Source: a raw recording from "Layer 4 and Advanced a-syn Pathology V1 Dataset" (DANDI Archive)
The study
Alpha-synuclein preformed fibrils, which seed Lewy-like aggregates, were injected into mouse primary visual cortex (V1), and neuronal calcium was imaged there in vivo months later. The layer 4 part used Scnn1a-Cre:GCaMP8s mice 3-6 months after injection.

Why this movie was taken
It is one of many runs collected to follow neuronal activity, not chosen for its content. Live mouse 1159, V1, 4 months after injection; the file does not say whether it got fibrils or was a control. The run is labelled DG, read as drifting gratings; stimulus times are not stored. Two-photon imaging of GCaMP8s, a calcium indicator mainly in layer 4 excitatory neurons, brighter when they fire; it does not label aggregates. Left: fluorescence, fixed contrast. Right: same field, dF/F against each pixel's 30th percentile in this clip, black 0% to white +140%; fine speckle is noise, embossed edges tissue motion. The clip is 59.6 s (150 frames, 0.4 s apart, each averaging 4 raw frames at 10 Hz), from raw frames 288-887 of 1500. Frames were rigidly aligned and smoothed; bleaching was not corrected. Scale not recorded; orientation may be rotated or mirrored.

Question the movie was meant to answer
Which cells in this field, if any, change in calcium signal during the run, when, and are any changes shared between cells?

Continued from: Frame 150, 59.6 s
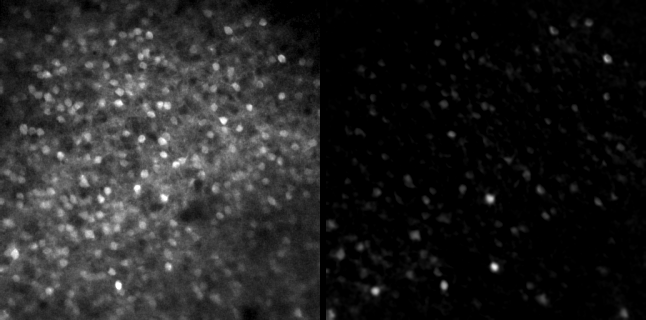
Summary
These are mainly layer 4 excitatory neurons of V1. In other work they receive thalamic input and pass it largely to layer 2/3, and around 90% of layer 4 neurons respond to some grating [PMC7092962]. Spiking admits calcium, which GCaMP8s reports, so signal lasting seconds suggests repeated firing. Activity here is sparse and keeps changing hands: about a dozen strongly bright somata at 0.0 s lie among hundreds of quieter neighbours. Groups rise nearly together at 4.4, 10.4, 16.4-16.8, 25.2 and 48.4 s, then fade at different times. Quiet spells fall at 12-16 s, briefly near 24.8 s, and from about 37 to 47 s, when only a few cells keep firing. Cells with staggered starts overlap near 31.6 s, and a different set is strong at 34.4 s. Firing is still passing between cells at 59.6 s, and none of the strongest starting neurons is strongly active then. The neuropil haze rises and falls by 10-20% in single steps, usually higher when more cells are active.

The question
The movie answers it partly. It clearly shows that many individual neurons change, and when: the neuron above the central dark area is bright at 0.0, 4.4-6.4 and 34.4 s, whereas the cell beside that area is prominent at 59.6 s. Compact, near-ceiling somata that also brighten in raw fluorescence are the safest evidence of firing. Some changes are nearly simultaneous. At 10.4, 16.8 and 25.2 s, six to eight neurons start in one 0.4 s step, more than expected if the same cells fired independently; at 48.4 s clearly active cells go from about six to fifteen. The neuropil is also shared: at 16.4 s it brightens by a fifth with no blur, while quiet somata gain only what the haze adds. A field-wide brightness change would scale them equally, so active local processes, in and slightly out of focus, are the likelier source then. Movement distorts other moments, mainly 0.8-1.2, 4.4, 10.0-10.8 and 21.6 s, and part of some dips, such as 48.8 and 58.0 s, may be brightness. Whether common onsets reflect gratings is unresolved, because stimulus times and movement records are missing; treatment effects cannot be judged.

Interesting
First, some neurons fire in repeated bouts with changing partners. The cell below the dark area does so at 2.8, 4.4, 8.4, 16.8 and, more weakly, 31.2 s; the upper-margin neuron of 10.4 s fires again at 45.6 s. This could reflect recurring preferred gratings or spontaneous bouts. I am fairly sure of the recurrence, unsure of the cause; aligning traces to repeated gratings would test it.

Second, close neighbours often diverge, as in the pair at 30.0 s and the lower-margin trio at 55.2 s. This fits the largely intermixed tuning known in mouse V1, where spatial clustering is real but weak [PMC4974656], but differing excitability would also fit. Confidence is moderate; tuning maps and neuropil-corrected pairwise correlations would help.

Third, many quiet somata sit within brightening neuropil, so local input and somatic output are partly separate. In other work layer 2/3 neuropil in V1 responds to gratings more reliably than somata and is coherent over at least 200 μm [PMC5519560]. Here it could carry visual or arousal-related input; locomotion raises layer 4 responses during visual stimulation but has little effect on excitatory cells in darkness [PMC5030095]. Movement coincides with the 4.4 and 10.4 s onsets but not with those at 16.4 and 48.4 s, so it is not required. Confidence that the haze is largely neural is moderate. Stimulus, treadmill and pupil records, plus a calcium-insensitive red marker to track brightness and depth, would test this.

